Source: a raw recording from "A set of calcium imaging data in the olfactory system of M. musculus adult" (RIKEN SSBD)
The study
The authors use two-photon GCaMP imaging in living adult mice to record sensory neuron cell bodies, their axon terminals in glomeruli, and mitral/tufted cell dendrites and cell bodies. They compare activity during nasal airflow (natural breathing, artificial sniffing or continuous flow) and during odors at several dilutions.

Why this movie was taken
It is one of a series of short scans of the dorsal bulb in an anesthetized mouse, recording ongoing activity of mitral/tufted cell dendrites in glomeruli with GCaMP3 (brighter when calcium rises). No odor is listed; sniff times and the airflow condition of this file are unknown. Both panels show the same 509 x 56 µm strip, about 0.66 µm per displayed pixel. Top: fluorescence in gray, fixed contrast, lightly smoothed. Bottom: dF/F against the mean of the whole movie, 5 µm blur: black no change, red to yellow to white increases (+12, +32, +60% or more), blue to cyan decreases (-10, -20%). Because the reference is the movie mean, not a resting period, blue means only below average. 120 frames, 0.061 s apart, 0.0 to 7.3 s. No motion or bleaching correction; detector offset not subtracted. No glomerulus is labeled.

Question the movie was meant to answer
Does mitral/tufted dendrite calcium change over time without a listed odor, and if so, where in the strip and with what timing?

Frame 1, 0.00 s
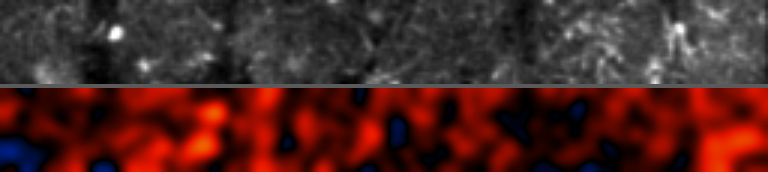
Mitral and tufted cells are the output neurons of the olfactory bulb. Each mitral cell, and most tufted cells, sends one apical dendrite into a glomerulus, where its tuft receives glutamate from sensory axons that share one odorant receptor. External tufted cells amplify this input, and periglomerular interneurons restrain it. In other work, many sensory neurons also respond to airflow pressure, so sniffing can drive glomeruli rhythmically without odor. Here GCaMP3 reports calcium entering the dendrites through synaptic receptors and voltage-gated channels as they depolarize and spike. It lags and smooths the spiking, but sampling at about 16 Hz should still catch sniff-paced or slower swings.

The dendrites form a fine, tangled neuropil, with the brightest filaments near one end of the strip. A few compact bright spots are probably tufted cell bodies or dendrites cut in cross-section, and the dark gaps are probably vessels or their shadows. Resting brightness also depends on expression and depth, so it does not rank activity.

Calcium signal is modestly above the movie average across most of the neuropil, most strongly in a patch at the bright-filament end and a smaller one near the opposite end. The tufts may be in a shared active phase, but bleaching from this first frame onward could look similar, and small speckles may be noise.

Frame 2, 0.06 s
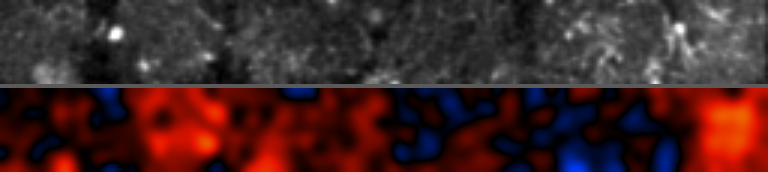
Two groups of tufts hold their calcium while the neuropil around them falls toward or just below its average, so the activity now looks local rather than shared. One group is the patch at the bright-filament end, now more compact and uniform, which climbs from about 9 to 12% above average. The other lies toward the opposite end, between two dark gaps, and holds about 8%. The second spans roughly 60 µm, about the size of a mouse glomerulus, and the first at least 45 µm before the strip cuts it off, so each is probably a set of sister dendrites driven by one receptor's axons. Their persistence over two frames argues against speckle noise, and uniform bleaching would not single them out.

The brightest filaments, just beside the end patch, sit near average, so resting brightness indeed does not mark activity. The wider fall is only about 3 percentage points in 61 ms, and the bulb shifts sideways by no more than about 0.1 µm. GCaMP3 fades with a decay of roughly 0.2 s in other cells [PMC4630588], so a step this small could be calcium clearing from the surrounding dendrites, or noise. Either way it weakens the idea of a strip-wide active phase.

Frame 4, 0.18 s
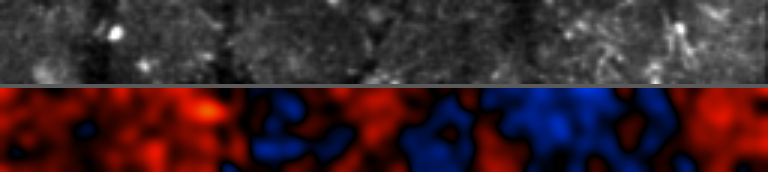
Neighbouring dendritic tufts are now behaving differently. Those among the brightest filaments slip only slightly below their movie average, to about 4% at 0.12 s and 2% at 0.18 s, with patches near 6%, and part of the mid-strip neuropil dips with them. So shallow a dip need not mean inhibition: these dendrites may simply be at rest, with larger calcium signals to come.

The adjacent end tuft behaves like the tail of a calcium transient. It falls smoothly from about 12% to 7% above average in 0.12 s, a time constant near 0.2 s, as expected of GCaMP3 while calcium is pumped out and buffered after input weakens. The border between the decaying tuft and the filaments probably separates glomeruli receiving different receptor inputs.

Toward the opposite end, the tufts between the dark gaps hold 6 to 7% with little decline, so their activity outlasts that of the end tuft. The two groups were therefore probably not driven by one shared event. No rhythm can be judged yet, and slight focus shifts could still contribute.

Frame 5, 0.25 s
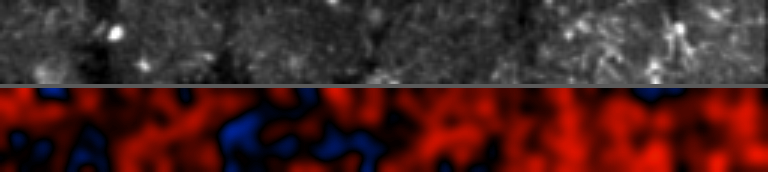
The dendrites among the brightest filaments fluoresce more strongly within one 61 ms frame, from about 2% below their movie average to about 7% above it, and the neighbouring mid-strip neuropil rises by about 4 points with them. The two together extend over roughly 180 µm, wider than a single glomerulus. If this is calcium, sensory input or external tufted cell bursts probably depolarized several glomeruli together, as a sniff could. GCaMP3 can begin rising this fast, and a real transient should then fade over the next few frames. The filaments keep their positions, which argues against a sideways shift, but not a focus change.

The rise is selective. The end tuft does not join: it stays near 7%, still on the tail of its earlier transient. The two zones match in level only because one is rising as the other fades, so the border between them still looks functional. Toward the opposite end, the tufts between the dark gaps lose some of their excess, and patches near the inner gap stay below average. Brightening of the whole frame would not leave these regions out.

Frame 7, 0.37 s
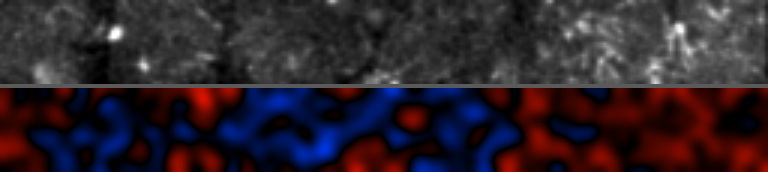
The dendrites lose most of the broad rise within about one tenth of a second. The filaments reach about 8% above average and the mid-strip neuropil about 5% at 0.31 s. One frame later the filaments are near 2% and the mid-strip near 1% below. This is quick, but not impossible for calcium. With a GCaMP3 decay near 0.2 s, as the end tuft has just shown, a one-frame loss of 6 points needs roughly a quarter of the resting brightness to depend on calcium, as it could in dendrites that are tonically active. Smaller falls of 2 to 3 points in the other regions at the same moment suggest that a shared brightness or slight focus change adds to it.

The end tuft continues its smooth decline to about 3%, and the tufts between the dark gaps drop to about 1%, so the activity present at the start is nearly over. The neuropil on the mid-strip side of the inner gap, which never joined the rise, slips to about 2% below average. This could reflect weaker or differently timed input to those glomeruli, although in dim tissue small signal changes also produce large dF/F. One rise and fall does not establish a sniff rhythm.

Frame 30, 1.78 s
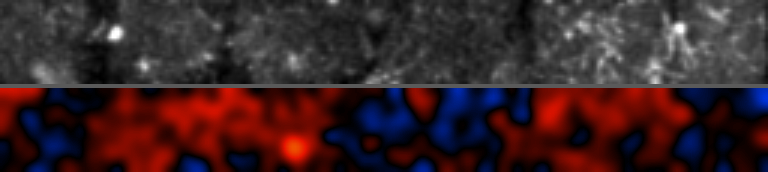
The dendrites among the bright filaments now pulse regularly. Their fluorescence peaks at 0.61, 0.98, 1.35 and 1.72 s, 4 to 10% above average, with troughs at 0.49, 0.86, 1.23 and 1.59 s, 4 to 7% below. The interval of about 0.37 s, near 2.7 Hz, lies within the 2 to 4 Hz breathing of anesthetized rodents, whose tufted and mitral cells lock to breathing even without odor [PMC7378796]. Breath-paced sensory input is therefore a likely drive. Breathing also moves the bulb, so movement could contribute. The mid-strip neuropil follows weakly, while the end tuft and the tufts between the dark gaps do not share the beat. The latter rise on their own around 0.74 to 0.86 s and again by 1.78 s.

A small structure in the neuropil just mid-strip of the inner gap adds the clearest local event so far. It begins to rise after about 1.0 s, reaches about 16% by 1.35 s and, despite two brief dips, is still near 14% at 1.78 s. It coincides with a compact bright spot and spans only about 15 to 20 µm, so it is probably one tufted cell body or thick dendrite. Repeated spiking would suit GCaMP3's slow decay, although a focus change could also brighten so small an object.

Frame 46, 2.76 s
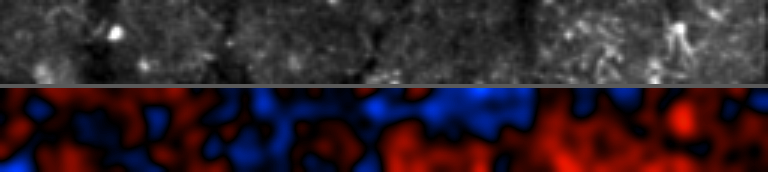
A second compact structure, the bright body with branches at the edge of the end tuft, now carries a local calcium signal. Slightly raised at 1.78 s, it climbs steadily from about 2.1 s, reaches about 18% at 2.45 to 2.51 s, then declines and is still about 9% above average at 2.76 s. A climb over 0.4 s and a gradual decline suit GCaMP3 during a burst of spikes. The signal also survives while the adjacent filaments complete two full cycles, so a shared brightness fluctuation cannot explain it, though a local focus shift remains possible. The branching suggests a tufted cell or a thick dendrite entering its tuft.

The filament dendrites keep their beat: peaks at 2.08 s (about 11%, the largest yet) and 2.45 s, troughs at 1.90, 2.33 and 2.70 s, and a new rise by 2.76 s. At the 2.08 s peak the raised zone ends sharply at the end tuft, as a glomerular border would. The tufts beyond the outer gap rise separately to 5 to 6% from 2.02 to 2.15 s and then fade.

The earlier active spot beside the inner gap has returned near its average by 1.96 s, which favours a transient over a lasting focus change. The two structures peak at different times, probably reflecting separate inputs or intrinsic bursting.

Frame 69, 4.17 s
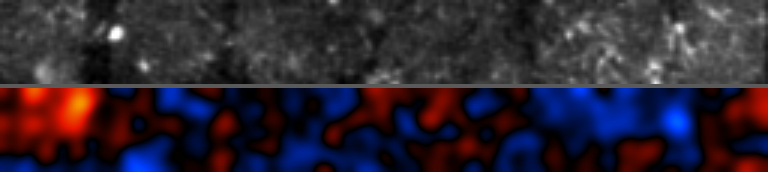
The tufts beyond the outer dark gap become active again. Near average through 3.98 s, they rise at 4.05 s and average 5 to 6% at 4.11 and 4.17 s, with a hot spot of 20 to 24% next to the gap. The raised area spans roughly 60 µm and stops at the gap, much as it did near 2.1 s, so these may be sister dendrites driven by one receptor's axons. The hot spot is less certain: it lies on the gap's edge, and the tissue there shifts sideways by about 0.3 µm at the same moment. The rest of the patch is raised as well, which an edge shift alone would not produce.

The filament dendrites continue their beat, with peaks at 2.82, 3.13, 3.56 and 3.92 s and the deepest trough so far, about 10% below average, at 3.37 s. The spacing is less even here, and the 3.13 s peak is weak in the filaments but clear in the mid-strip neuropil. From about 4% below at 3.80 s they reach about 10% above at 3.92 s, then fall over three frames to about 4% below at 4.11 s. This rapid rise and slower fall resembles a calcium transient. The pulse largely spares the end tuft, which again marks a boundary there. The branched body declines to about 9% below average, so its earlier elevation has ended.

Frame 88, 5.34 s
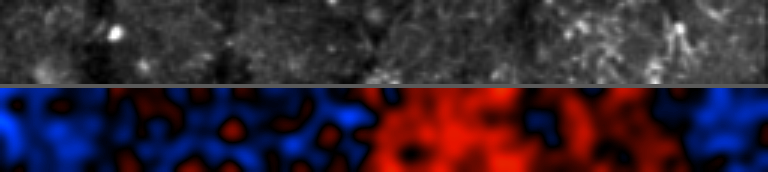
The mitral/tufted tufts keep their breathing-range rhythm, and mid-strip neuropil now leads it visibly. The filaments peak at 4.23, 4.66, 4.90 to 4.97 and 5.34 s and reach troughs 5 to 9% below average at 4.47, 4.84 and 5.21 s, a mean interval near 0.37 s. At 4.54 s mid-strip neuropil is already about 4% above average while the filaments are still 4% below. The same order returns at 5.28 s, with the filaments joining by 5.34 s. Around 5.03 s the neuropil between the inner gap and the narrow mid-strip gap is raised while the filaments are falling. Airflow-driven sensory input could pace several glomeruli at slightly different phases.

The renewed rise begins sharply at the narrow mid-strip gap, perhaps a glomerular border, and the end tuft stays low through peaks and troughs alike. Such abrupt limits are easier to explain by separate glomeruli than by movement of the whole bulb, though movement may still contribute. A compact cluster beside the narrow gap brightens on its own, raised from 4.41 to 4.97 s and reaching about 15% at 4.54 to 4.60 s. It is probably a few dendrites or a tufted cell, cut by the strip's edge. The patch beyond the outer gap has lost its 4.17 s signal. Without a sniff record, coupling to breathing remains a guess.

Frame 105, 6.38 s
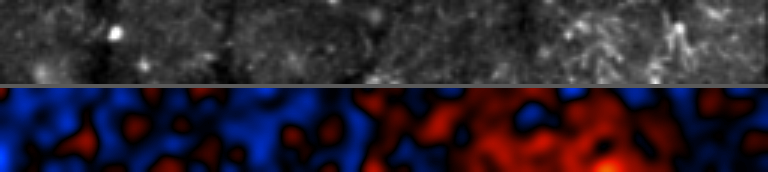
The mitral/tufted tufts from the narrow mid-strip gap through the bright filaments continue the rhythm over the same territory, about 180 µm wide and enough for two or more glomeruli. The filaments peak at 5.34, 5.70 and 6.07 s and are rising again at 6.38 s. Troughs at 5.58 and 5.95 s reach 7 to 8% below average, and the one at 6.26 s only about 4% below. The interval stays near 0.37 s.

Breath-paced sensory input could drive these glomeruli together. Each rise takes about two frames and each fall three to four, roughly 0.12 and 0.22 s. That asymmetry, and a fall lasting about as long as GCaMP3's decay, are what small calcium transients riding on a steady level would give. The end tuft shows no matching beat: it stays within about 4% of its average with no fixed relation to the peaks, although it lies directly beside the filaments. A breathing-related tilt would be expected to change gradually across that border.

The tufts beyond the outer gap rise again by about 5% at 5.70 to 5.76 s and fade by 5.89 s. They have done so more than once, without following every cycle. Without a sniff record, airflow coupling remains a guess.

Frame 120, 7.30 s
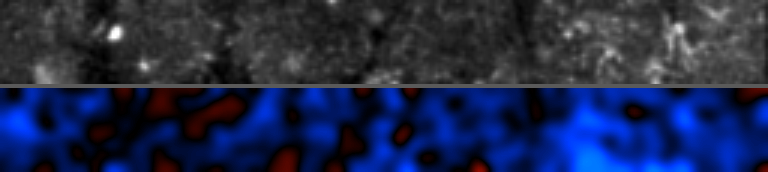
The mitral/tufted tufts complete further cycles, and the spatial order of the rhythm is now clear. The filaments peak at 6.44, weakly at 6.74 to 6.80 and again at 7.12 s, with troughs at 6.63 and 6.99 s and a new low at 7.30 s. Mid-strip neuropil rises first at 7.05 s. At 6.87 to 6.93 s the tufts between the inner gap and the narrow mid-strip gap are raised while the filaments are already low. Over all cycles so far, mid-strip leads the filaments by about 15 ms, and the weaker swing across the narrow gap trails them by about 70 ms.

The swing is also confined. It averages about 11 points from trough to crest in the filaments and 7 to 8 in the mid-strip, drops to about 2 or 3 across the narrow gap, and vanishes within about 20 µm at the end tuft. These steps fall at or near the anatomical gaps and the end-tuft border, as glomeruli with different inputs would give. The whole strip does sway sideways with the same rhythm, but only by about 0.15 µm, and equally where brightness does not pulse. The filaments fall from about 4% above to 7% below average in the last two intervals while staying equally crisp, so a focus shift is not evident. Calcium paced by airflow or breathing is the better reading. Without a sniff record or a calcium-insensitive marker it is not proven.

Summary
Mitral and tufted cells send tufts into glomeruli, where sensory axons excite them, external tufted cells amplify that input and interneurons restrain it. GCaMP3 reports the resulting calcium. Here the bright-filament dendrites rise and fall by about 11 percentage points from trough to crest throughout the movie. They show 20 peaks between 0.31 and 7.12 s, one every 0.36 s (2.8 Hz), within the 2 to 4 Hz breathing of anesthetized rodents [PMC7378796]. The mid-strip tufts pulse with them at about two thirds of that size, the tufts beyond the narrow mid-strip gap only weakly and later, and the end tuft hardly at all.

Slower local events appear on top. The end tuft decays from about 12% to average between 0.06 and 0.4 s, and the tufts between the dark gaps start about 8% high. Three compact structures then rise in turn: one near the inner gap (about 1.3 to 1.9 s), a branched body beside the end tuft (2.1 to 2.9 s) and a cluster at the narrow gap (4.4 to 5.0 s). The tufts beyond the outer gap rise near 2.1, 4.1 and 5.7 s. The extra brightness at 0.00 s lies mostly in tufts that settle within half a second. After the first second no steady decline dominates, so bleaching is minor.

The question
Yes, fluorescence changes over time without a listed odor, in two ways. A regular 2.8 Hz rhythm occupies about 180 µm from the narrow mid-strip gap through the bright filaments. Irregular events of a few tenths of a second occur in single tufts or compact structures elsewhere.

Several observations favour calcium for the rhythm. It steps down sharply at the narrow gap and the end tuft. It brightens dim neuropil and bright filaments by a similar fraction. It rises in about two frames and falls in three to four, compatible with the 0.2 s decay seen in the end tuft. The strip also sways sideways by about 0.15 µm at the same rate, but equally where brightness does not pulse, and the filaments stay equally crisp throughout the cycle. Focus change or another optical effect is not excluded. Without a sniff record, coupling to airflow remains untested.

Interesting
First, neighbouring tufts follow the rhythm to very different degrees and at different phases. Mid-strip leads the filaments by about 15 ms, and the weak swing across the narrow gap trails by about 70 ms. Glomeruli may receive airflow-driven input of different strength and timing. In other work mitral and tufted cells lock to breathing without odor [PMC7378796]. I am confident of the rhythm and its borders, moderately confident that it is calcium. Recording respiration, imaging a calcium-insensitive red marker alongside, and stopping or changing nasal airflow in a tracheotomized mouse would test this.

Second, compact structures rise separately for a few hundred milliseconds, the branched one climbing and declining gradually through several cycles of its neighbour. They may be tufted cells or thick dendrites bursting, with moderate confidence for the branched body. Volume imaging, motion correction and blockade of glutamate receptors would test whether the events are real and need synaptic input.

Third, the tufts beyond the outer gap rise three times by about 5 to 6% without following every cycle. They could be one glomerulus's sister dendrites activated together. Confidence is low: the rises are small, and the hot spot of over 20% at 4.17 s lies on the gap's edge during a slight sideways shift. Longer recordings with odor-mapped glomeruli would test this.

